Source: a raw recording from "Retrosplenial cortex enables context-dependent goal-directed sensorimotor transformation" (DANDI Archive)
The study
Thirsty head-fixed mice lick for water within 1 s of a single-whisker deflection, rewarded in only one of two alternating background noises; licking after a tone is always rewarded. The authors ask how context changes cortical activity flow from sensation to movement, imaging left dorsal cortex through the cleared skull, sometimes with a blue laser aimed at one site per trial.

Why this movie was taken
One of many sessions, not chosen for its content. Awake mouse PB197 is a calcium-insensitive control, probably without ChR2; tdTomato (inferred) reports blood, movement or stray light, not calcium. One grey panel: dF/F minus each pixel's 25th percentile, -3.7% (black) to +2.4% (white), no haemodynamic or motion correction. Anterior right, lateral up, midline along the bottom; top right corner is outside the brain. Pixels 27.8 µm before 2x enlargement; single cells unresolved. 200 frames, 0-19.9 s, five raw frames averaged each; four 5 s trials joined, with jumps every 5 s. Pink noise (whisker rewarded). Laser: 1-2 s at x 61%, y 60% (from left, top); 6-7 and 11-12 s just off the left edge; 16-17 s at x 94%, y 74%. First three trials: no stimulus, no lick response. Whisker deflection 16.0 s, first lick about 16.9 s, water.

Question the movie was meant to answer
Without a calcium signal, does brightness change around laser, whisker stimulus or licking, and if so where and when?

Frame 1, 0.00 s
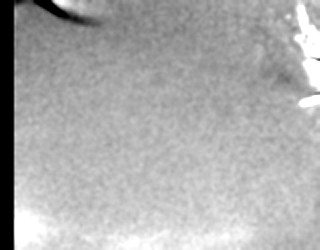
This is the left dorsal cortex of an awake, thirsty mouse. Posterolateral whisker somatosensory cortex receives touch signals from the thalamus, frontal motor areas help prepare and drive licking, and retrosplenial cortex lies posteriorly beside the midline. In a calcium-reporting mouse, fluorescence would follow the spread of activity from sensation to movement. Here the fluorophore, inferred to be tdTomato, does not sense calcium, so neurons could affect it only indirectly. In other work, active neurons dilate arterioles, and over roughly a second or more the changing blood volume and oxygenation alter how much light haemoglobin absorbs. Brain movement and laser light can also change brightness, and a laser effect need not mean that neurons were silenced, since this mouse probably lacks ChR2.

One second before the first laser pulse, the cortex shows a gentle gradient rather than an active-looking area over whisker or motor cortex: lateral cortex sits slightly below its own low baseline, central cortex about 0.8% above it and the midline about 1.6% above it. The posterior end of the midline is brightest. Less absorbing blood near the sagittal sinus could explain this, as could slight movement or uneven light. A faint dark frontal patch may be vascular, but it lies close to the saturated region outside the brain, where small shifts produce large changes. One frame cannot separate these.

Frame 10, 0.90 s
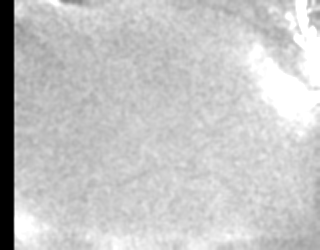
The frontal edge of the cortex brightens abruptly before any laser, stimulus or reported lick, so none of these can be the cause. The anterolateral frontal tissue, including the earlier dark patch, exceeds +2.4% by 0.20 s, the bright area is largest around 0.3-0.4 s, and it then holds with a slight retreat. In a calcium-reporting mouse this could pass for frontal motor activation, but here the fluorophore cannot report calcium.

The onset is also too fast for a typical blood response to local activity. A small shift of the brain or head is more likely: the patch has a sharp outer border along the brain's edge, and the dark crescent at the far posterolateral border shrinks over the same 0.2 s. Displaced blood in large frontal veins, or stray light, could contribute.

The rest of the cortex brightens slowly and broadly toward 0.9 s, without a whisker-cortex focus, perhaps through a diffuse blood-volume change or drifting illumination. The posterior midline stays bright.

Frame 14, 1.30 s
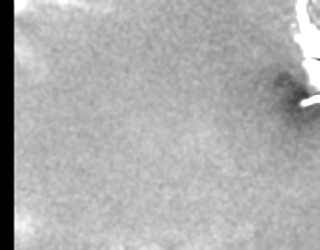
The frontal edge of the cortex reverses from bright to dark as the laser starts, but the laser is aimed well behind and medial to it, where no distinct bright or dark spot forms. The reversal is complete in the 1.00 s frame. The dark patch then weakens at 1.10 s, deepens and spreads at 1.20 s, reaching the bottom of the scale (-3.7%), and fades by 1.30 s.

In a calcium-reporting mouse this could be mistaken for silenced frontal cortex. Here it cannot report a calcium decrease, and local blood volume rarely swings this fast. Movement probably contributes: tissue at the opposite, posterolateral border brightens as its dark crescent disappears, and a sharp bright streak sits inside the frontal patch. Unsteady laser or stray light is also possible. The laser may have startled the mouse, but the earlier jump without laser makes one coincidence weak evidence.

The remaining cortex dims slightly and broadly, including the midline, without a focus in whisker cortex.

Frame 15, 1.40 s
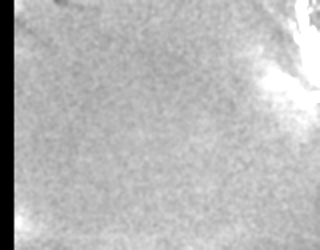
The brain probably shifts back relative to the camera. Within one 0.1 s step, the anterolateral frontal tissue flips from dark to above +2.4%, while the posterolateral border flips the other way and its dark crescent returns. This is nearly the arrangement seen at 0.3-0.4 s, before any laser. Opposite changes at opposite edges fit tissue and vessels sliding across steep brightness borders, as might happen when an awake mouse braces or moves its body, although the frames do not show the mouse itself.

The laser is scheduled to stay on throughout, so lasting suppression of frontal neurons could not explain both signs, even in a calcium-reporting mouse. The flip also weakens the link between laser onset and the earlier darkening, though a startled mouse could still be moving. A blood response would be slower, and stray light alone would not readily brighten one edge while darkening the other.

The cortex at the laser target still shows no distinct spot, and whisker cortex shows no focus. The remaining cortex brightens slightly and diffusely.

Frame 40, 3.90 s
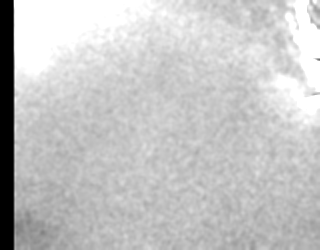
The optical signal at the cortical borders keeps changing after the laser ends at 2 s, so the laser cannot be holding these patterns in place. Anterolateral frontal tissue is still strongly bright at 2.20 s, while the posterolateral border is dark. The brain probably jerks between 2.60 and 2.90 s: the frontal patch nearly collapses, re-expands by 2.70 s, and collapses again by 2.90 s, while the posterolateral border turns bright at 2.80 s and stays so. The laser target shows no focal change during or after the pulse.

Between 3.50 and 3.90 s, posterolateral tissue brightens far inward, past +2.4%, while the posterior midline turns from bright to dark. With calcium imaging, this could pass for whisker or auditory activation, but no whisker stimulus or lick occurred. The opposite medial and lateral changes suggest head or brain tilt; shifting stray light or blood content could contribute. Because the frontal edge is bright too, a simple front-to-back slide no longer suffices.

Elsewhere, cortex stays bright until 2.00 s, falls by about 0.8% over the next 0.2 s, just after laser offset, stays low to about 3.10 s and then rebrightens. The long trough and recovery are slow enough for a blood-volume change, but the first fall is fast for one, so movement or changing light probably adds to it.

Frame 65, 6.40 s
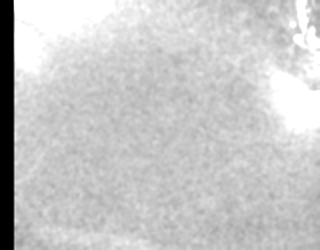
The brain probably keeps shifting slightly, with posterior cortex tilting one way and then the other. Before any new laser, the frontal patch enlarges and the posterior midline reaches its darkest at 4.20-4.30 s; that dark area fades by 4.60 s and partly returns by 4.80 s as the posterolateral brightness retreats. The posterior midline is bright at 5.20 s, but a new trial began at 5.0 s, so that reversal cannot be timed.

Within the new trial, the posterior midline corner loses its brightness by 6.00 s. Posterolateral tissue then brightens far inward in one step at 6.10 s, within 0.2 s of laser onset, while structures outside the brain rearrange; the midline corner is darkest at 6.20 s and both have partly reversed by 6.40 s, as the frontal patch re-expands. This repeats the medial-lateral opposition of the last note, supporting tilt. A startle, or laser light from just beyond the posterior edge, could contribute, but similar posterolateral brightness appeared at 3.90 s without it. A thin curved bright line with a vessel's course runs through central-medial cortex from 5.0 s and has nearly faded by 6.40 s; displacement or a paler vessel could draw it.

The remaining cortex is dimmer at 4.70-5.60 s and brighter by 6.40 s, diffusely, as blood volume or illumination might cause.

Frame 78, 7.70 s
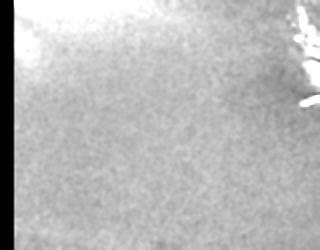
The head, and the brain with it, probably shifts abruptly between 7.50 and 7.70 s, at least 0.5 s after the laser ends. Anterolateral frontal tissue flips from bright to darker than its surroundings, a sharp bright streak appears there, and posterolateral tissue brightens again. This resembles the 1.00-1.30 s pattern, so that darkening did not need the laser. The bright structures outside the brain rearrange in the same step, which neurons or cortical blood could not cause; this favours head movement over brain movement within the skull, though shifting stray light could contribute.

Before this, posterolateral brightness retreats by 6.80 s while the laser is scheduled to be on, and the frontal patch shrinks from 6.50 to 7.50 s with no clear step at laser offset. Most of the cortex, however, stays bright to 7.00 s and falls by 0.4-0.5% within the next 0.2 s, just after the laser ends, then holds. A similar fall followed the first pulse. Rising blood volume would absorb more light, but this onset is fast for blood alone, so movement or changing illumination could contribute. Whisker cortex shows no focus.

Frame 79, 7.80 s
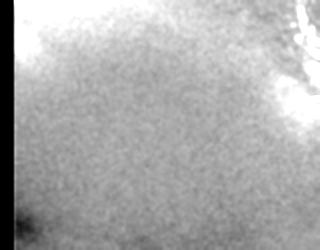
The mouse's head or brain probably shifts again, this time into the tilted position seen around 3.90-4.30 s. Within one 0.1 s step, anterolateral frontal tissue flips from darker than its surroundings to above +2.4%, and the posterior midline corner, over or beside retrosplenial cortex, falls from slightly bright almost to the bottom of the scale; the rest of the midline darkens by about 1% with it. Posterolateral tissue stays bright, unlike in the 1.40 s flip, so a front-to-back slide alone does not explain this; the medial-lateral opposition again favours a tilt component. Shifting stray light could add to it.

The laser ended 0.8 s earlier, and this trial has no whisker stimulus or lick response, so no task event explains the step. With calcium imaging, it could pass for frontal activation with retrosplenial suppression. Here the fluorophore cannot report either, and a local blood response would develop more slowly, though large veins near the midline could be displaced by movement. The remaining cortex drops by about 0.5% in the same step, also too fast for a typical blood response, without a focus in whisker cortex.

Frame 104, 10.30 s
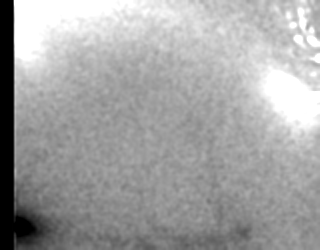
The mouse's head or brain probably moves out of the tilted position and back again, with no laser, whisker stimulus or reported lick anywhere in the interval. By 8.20 s the anterolateral frontal brightness shrinks and the dark posterior midline corner nearly vanishes. After a partial return around 8.50-8.60 s, both are weak by 9.00 s and the frontal brightness is almost gone at 9.20 s. Then the tissue snaps back: frontal brightness returns in one step at 9.30 s and the midline corner is fully dark by 9.40 s, with a fainter dark band along the midline, where the sagittal sinus lies. Such paired, opposite, abrupt changes at distant edges fit movement better than local blood flow.

Posterolateral tissue, however, dims by 9.40 s while the posterior midline darkens, so the medial-lateral tilt favoured earlier does not explain every shift; several directions of movement, or stray light, are probably involved.

The remaining cortex brightens slightly toward 8.60-9.20 s, then loses about 0.6% within the same 0.2 s snap, without a whisker-cortex focus, so movement or light explains that fall better than blood. At 10.30 s the frontal edge is still bright, the posterior midline is darker and posterolateral tissue is bright again, but the new trial at 10.0 s prevents timing these changes. A faint dark line runs through medial frontal cortex with a vessel's course, ending near a dark spot at the midline.

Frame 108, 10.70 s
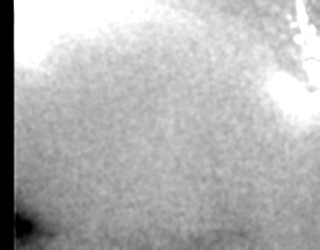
The cortex brightens broadly, probably because slightly less blood is absorbing its fluorescence or because the light reaching the camera increases. After little change at 10.40 s, the whole dorsal surface lightens by roughly half a percent over the next 0.3 s, with no focus in whisker cortex. The bright posterolateral area spreads inward too. Falling blood volume would act in this direction, but 0.3 s is fast for a typical vascular change, so illumination or small movement could contribute. The mouse has received no laser or whisker stimulus in this trial, and no lick response is recorded.

A separate, abrupt head shift probably occurs between 10.60 and 10.70 s: bright structures outside the brain merge and the anterolateral frontal patch retreats in one step, while the cortical brightening was already under way. The posterior midline stays dark, so this is not a full return from the earlier tilted position. The faint dark line in medial frontal cortex fades, leaving its nature unresolved.

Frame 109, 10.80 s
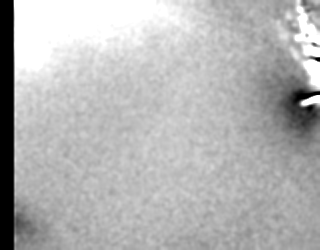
The mouse's head probably swings out of the tilted position, continuing the shift that began by 10.70 s. Within 0.1 s, anterolateral frontal tissue flips from above +2.4% to much darker than its surroundings, with a sharp bright streak inside it. The dark posterior midline corner, over or beside retrosplenial cortex, recovers from about -3.5% to -1.1%. This reverses the 7.80 s step, and bright structures outside the brain rearrange with it, which cortical neurons or blood could not cause. Shifting stray light could still contribute.

The laser is not due until 11.0 s, and this trial has no whisker stimulus or lick response. Frontal darkening like that at 1.00 s and 7.70 s has therefore now appeared twice without laser, further weakening a laser explanation for the first. With calcium imaging it could pass for frontal suppression.

The remaining cortex continues its broad, slight brightening, without a whisker-cortex focus. Less absorbing blood could contribute, but movement or illumination remains possible.

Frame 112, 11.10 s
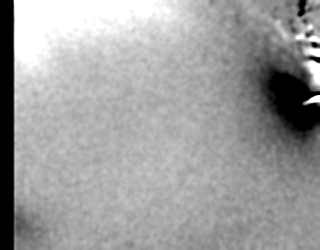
The mouse's head probably keeps moving, so the frontal cortical edge does not settle. Anterolateral frontal tissue returns almost to mid-grey at 10.90 s, darkens again at 11.00 s and expands into a large area at the bottom of the scale by 11.10 s. Structures outside the brain merge and separate in the same steps, supporting movement over a vascular response, although shifting stray light could contribute.

The laser starts at 11.0 s just beyond the posterior edge, far from this patch. The deepest darkening again closely follows laser onset, as at 1.20 s, so a startle movement or a light effect remains possible. But the patch was already dark at 10.80 s, and no similar frontal darkening followed the 6 s pulse at the same site.

Nearby posterior cortex shows no new focal spot; its dark midline corner deepens again to about -2.5% at 11.00 s and then weakens by 11.10 s. The remaining cortex dims slightly and diffusely, without a whisker-cortex focus.

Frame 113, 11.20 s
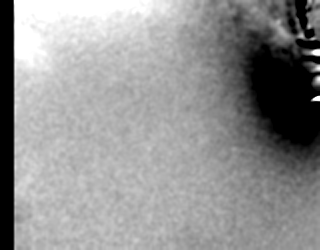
The mouse's head or brain probably moves further in the direction begun by 11.10 s. Within 0.1 s the saturated dark area over anterolateral frontal cortex extends laterally, backward and toward the midline, with a graded margin. The dark posterior midline corner, over or beside retrosplenial cortex, almost disappears, and the bright posterolateral area retreats slightly. Bands outside the brain rearrange too, again favouring movement or shifting stray light over a local blood response, which would be slower.

With calcium imaging, this could pass for frontal suppression spreading during the laser, but this fluorophore cannot report it. As at 1.20 s, the darkening is deep 0.2 s after laser onset, so startle or a light effect stays open. Laser light leaking in near its posterior target could help lighten the midline corner, although that corner had also lightened at 10.80 s, before the pulse. Whisker cortex still shows no focus.

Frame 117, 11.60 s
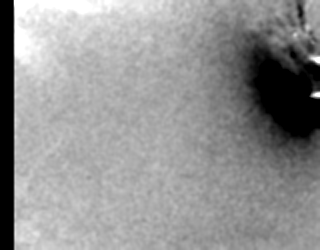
The mouse's head or brain probably reaches the far end of its movement at about 11.40 s and then starts back, all while the laser is scheduled to stay on. The saturated dark area over anterolateral frontal cortex is largest at 11.40 s, shrinks slightly by 11.50 s and is back to about its 11.20 s size by 11.60 s. Over the same steps, the posterior midline corner, over or beside retrosplenial cortex, goes from slightly dark to bright and then fades, while posterolateral brightness retreats and partly recovers.

These linked, reversible changes at separate edges fit tilt or sliding better than local blood flow. A faint diagonal line in posterior cortex at 11.40 s may be a displaced vessel edge. Steady laser light alone would not explain the reversal, though a startle at laser onset could have added to the movement. The midline brightening lies nearer the laser, but also fades before the pulse ends. Central cortex and whisker cortex show no focus.

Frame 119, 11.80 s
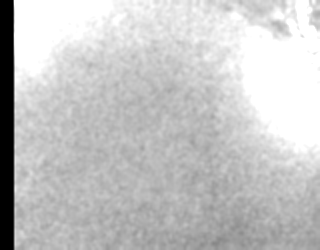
The mouse's head or brain probably swings back quickly, undoing the frontal darkening while the laser is still scheduled to be on. Anterolateral frontal tissue loses most of its saturated dark area by 11.70 s, keeping a small remnant beside a bright streak, and by 11.80 s is above +2.4% over an even larger area. This swing of more than 6% in 0.2 s is too fast for a typical local blood response. As at 1.40 s, both signs occur during one pulse, so sustained neuronal suppression could not explain them, even in a calcium-reporting mouse.

Unlike at 1.40 s, posterolateral tissue brightens too, and by 11.80 s so do the lateral border and, more weakly, much of the central cortex. A pure slide or tilt does not readily explain this; a change in head height or added stray light may contribute. The posterior midline corner darkens slightly at 11.70 s, then largely recovers. Neither it nor whisker cortex shows a distinct bright focus.

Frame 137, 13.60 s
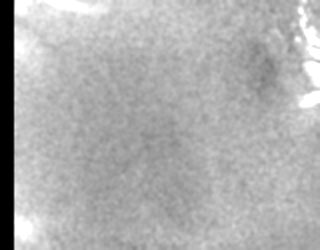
The mouse's head or brain probably relaxes gradually from its displaced position, mostly after the laser ends at 12.0 s. Anterolateral frontal tissue stays above +2.4% to 12.40 s, then loses that brightness over the next second; a small dark patch emerges there by 13.30 s and is clearer at 13.60 s. Posterolateral brightness recedes, returns by 12.70 s, then shrinks again, while the posterior midline corner darkens briefly at 12.20 s and then brightens. These edges do not change together, so one shift along a single axis is insufficient; stray light may contribute.

Central and posteromedial cortex loses about 0.8% between 12.40 and 12.70 s, stays low to 13.30 s and partly recovers by 13.50 s. The trough could be blood filling and then leaving the tissue, but its onset is fast for blood. Broad dimming also followed the first two pulses. In other work, blue light alone dilates brain arterioles without any opsin [PMC5290324], and the fluorescence of an activity-independent protein falls when mice see stimulation light [PMC12119086]. But this dimming has no focus at the laser site, and arousal, settling or illumination drift could explain it. Whisker cortex shows no focus.

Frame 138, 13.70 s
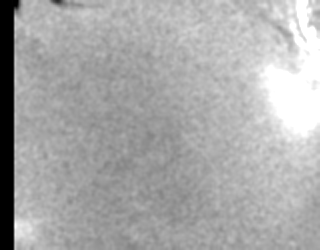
The mouse's head or brain probably shifts abruptly, ending the gradual settling of the last note. Within 0.1 s the small dark patch in anterolateral frontal cortex disappears, and tissue at the adjacent frontal edge, slightly more anterior and medial, jumps above +2.4%. The posterolateral border loses its brightness and regains a dark crescent, and bright structures outside the brain merge. Opposite signs at opposite edges match the 1.40 s flip, so the brain probably slid back across the same steep brightness borders. Stray light alone would not easily do this, although it could add to the frontal brightening.

The laser went off 1.7 s earlier and this trial has no whisker stimulus or lick response, so this same flip now occurs without laser, which weakens any laser explanation for the one at 1.40 s. With calcium imaging it could pass for frontal activation.

The posterior midline corner dims only slightly. Central cortex and whisker cortex barely change, arguing against a brain-wide blood or illumination step.

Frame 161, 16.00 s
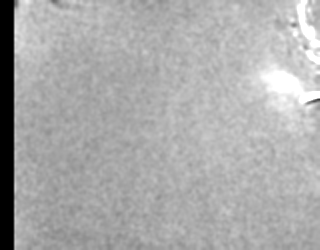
Blood volume in the cortex probably falls before the trial ends, because most of the dorsal surface brightens gradually, by about 1%, from 13.70 to 14.70 s, as haemoglobin absorbs less light. Thin, curved bright lines strengthen in central-medial and frontal cortex over the same second, are clear by 14.50 s and persist to 14.90 s. They follow courses like vessels and have no dark partner on either side, so narrowing or paler vessels are plausible, though a change in height or focus could also draw them. This slow rise follows the 12.40-13.30 s dimming and strengthens, without proving, a blood contribution to it. No stimulus or reported lick accompanies it.

The next trial starts at 15.0 s, so the darker cortex at 15.20 s cannot be timed. Within it, the frontal patch enlarges and the whole midline darkens, most deeply at its posterior corner at 15.70 s, and both reverse by 16.00 s. This resembles the earlier movement and comes before whisker deflection and laser. At 16.00 s, as both begin, neither whisker cortex nor the frontal laser target shows a focus; any response must be judged against this unsteady baseline.

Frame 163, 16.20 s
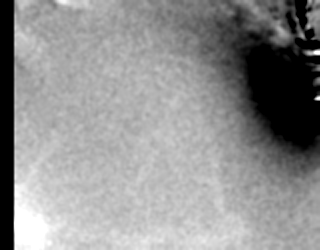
The mouse's head or brain probably jerks as whisker deflection and laser begin, long before the first lick at about 16.9 s. Anterolateral frontal tissue swings from above +2.4% to a small saturated dark patch by 16.10 s, then a large one by 16.20 s, while the posterior midline corner, over or beside retrosplenial cortex, becomes strongly bright. Structures outside the brain rearrange too. Thin bright lines with vessel-like courses reappear, a diagonal one in posterior cortex as at 11.40 s and one in frontal cortex as at 14.50 s. Neither calcium nor, at this speed, local blood flow readily explains the frontal swing.

In other work, trained mice move tongue and jaw more after a whisker stimulus, before they lick [PMC8285666], but similar darkening followed the 1 s and 11 s pulses without one. Deep frontal darkening 0.2 s into three of four pulses keeps a laser-linked startle or light effect open. The frontal target shows no distinct spot, only the graded edge of the dark area beside it. Whisker cortex brightens by about 0.3%, no more than its surroundings, as expected here: a related study found no clear whisker response in tdTomato mice [PMC8285666].

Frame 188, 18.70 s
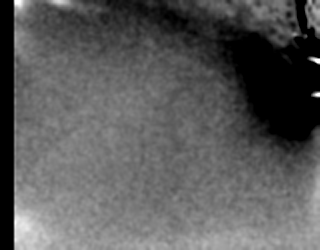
The mouse's licking brings the largest changes so far, and movement and blood probably both act. Movement is already growing before the first lick at about 16.9 s: a dark crescent returns at the posterolateral border by 16.40 s, the midline exceeds +2.4% by 16.60 s, and the frontal darkness jumps outward at 16.80 s. By 17.40 s, saturated darkness covers the lateral as well as the frontal cortex. It remains at 17.90 s and withdraws laterally by 18.70 s, leaving the frontal patch. The laser ended at 17.0 s, so it cannot sustain this spread.

Central cortex then darkens far beyond its earlier swings, from about +1.2% at 16.60 s to -2.1% at 18.00-18.10 s, and partly recovers by 18.60 s. About three quarters of the imaged surface loses more than 1%. With calcium imaging, this could pass for widespread suppression during licking. Its breadth, its low point just over a second after the first lick and its slow recovery suit rising blood volume, which in other work fluctuates across wide cortical areas with arousal [PMC4922613], though head height or focus could add to it. Thin bright lines in posterior, central-medial and frontal cortex from 16.30 s, and a dark curved one in frontocentral cortex around 17.60-18.00 s, may be vessels changing calibre, or displacement. Whisker S1 itself never reaches the scale limit and shows no separate focus.

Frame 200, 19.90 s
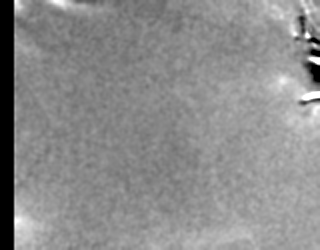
The mouse's head or brain probably settles as licking and swallowing wind down, although only the first lick is timed. The lateral darkness is mostly gone by 19.10 s, and the saturated frontal patch shrinks from its edges, is small by 19.30 s, grows back briefly at 19.40 s and is only faint by 19.50 s. A small bright spot, well lateral to the laser target, replaces it by 19.70 s. Structures outside the brain rearrange alongside, and the posterior midline corner loses some of its brightness by 19.90 s.

Central cortex is still about 1.1-1.4% below baseline at 19.00-19.40 s, the tail of its deep fall after the lick, and climbs to about -0.6% by 19.90 s. This slow, diffuse recovery could be blood leaving the tissue, but settling or illumination could also cause it.

Whisker cortex, now clear of the lateral darkness, shows no focus, though 3 s after deflection a brief response would be over. Across these four trials, the largest changes sit at the brain's edges, around laser and licking but also without either, so movement and stray light could mimic frontal activation or suppression without calcium.

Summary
In a calcium-reporting mouse, fluorescence would track activity from whisker cortex toward frontal motor cortex. This mouse's fluorophore, inferred to be tdTomato, ignores calcium, so its cortex changes brightness through blood absorption, movement or stray light.

The fastest and largest changes sit at the brain's borders. Anterolateral frontal tissue brightened by 0.20 s, darkened at 1.00-1.20 s and flipped bright at 1.40 s. Similar flips came without laser at 7.70-7.80, 10.80 and 13.70 s, often with changes at the posterior midline or posterolateral border and in structures outside the brain. Head or brain movement probably explains most of them. Frontal darkness spread at 11.10-11.40 s and 16.10-16.20 s, both during laser. Around licking, it covered lateral cortex by 17.40 s and had nearly gone by 19.50 s.

Central cortex changed by about 1% or less until the lick trial, dimming after 2.0, 7.0 and 12.4 s and brightening at 13.70-14.70 s. It then fell by about 3.3%, from 16.60 to 18.10 s, slowly and widely enough for blood to contribute. At 19.90 s it was spatially nearly even but still about 0.6% below baseline.

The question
Partly. Brightness does change without a calcium signal. Anterolateral frontal cortex reached or approached the scale limit about 0.2 s into three of four pulses (1.20, 11.20 and 16.20 s). At 6 s the posterolateral border jumped instead (6.10 s), and milder frontal darkening occurred without laser (7.70, 10.80 s). No distinct spot above about 0.1% formed at either laser target inside the field. Whisker cortex brightened no more than its surroundings after deflection (16.00-16.20 s). Darkening grew before the first lick (16.60-16.80 s) and was widespread and deepest at 17.40-18.10 s; central cortex reached -2.1% just over 1 s after the lick.

Only one trial had whisker deflection and licking, and it also had laser, so their causes cannot be separated.

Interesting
1. Central cortex dimmed broadly after the first three pulses, by 0.6-0.7% at 0.6-1.2 s after laser offset, and much more around licking. In another session of this mouse, its three no-lick pulses were also followed by falls (0.2-0.7%), and a tone-and-lick trial gave a similar large fall; a second control mouse showed no consistent fall after its no-lick pulses. This could be arousal-linked blood filling, dilation by blue light [PMC5290324], or a response to seeing the light [PMC12119086]. Confidence is low to moderate, because such falls lie within ordinary fluctuation and movement could look alike. Green reflectance imaging with sham and real laser, plus pupil tracking, would test it.

2. The mouse may flinch at laser onset, given the frontal darkening 0.2 s into three pulses. Confidence is low: in another session of this mouse, rapid frontal darkening followed only the pulse paired with a tone, and a laser-free recording had six comparable frontal drops in 30 s. Face and head video over many trials, with a visible light decoy and a laser aimed at the head holder, would separate these.

3. Thin bright lines with vessel-like courses appeared in central-medial cortex at 5.0 s and in central-medial and frontal cortex by 14.50 s, returned with a posterior one at 16.2-17.9 s, and a dark one crossed frontocentral cortex near 18 s. They could be vessels narrowing and dilating, but confidence is low because movement or focus can draw such lines. Motion registration and a plasma dye, with vessel diameters measured at higher magnification, would decide.

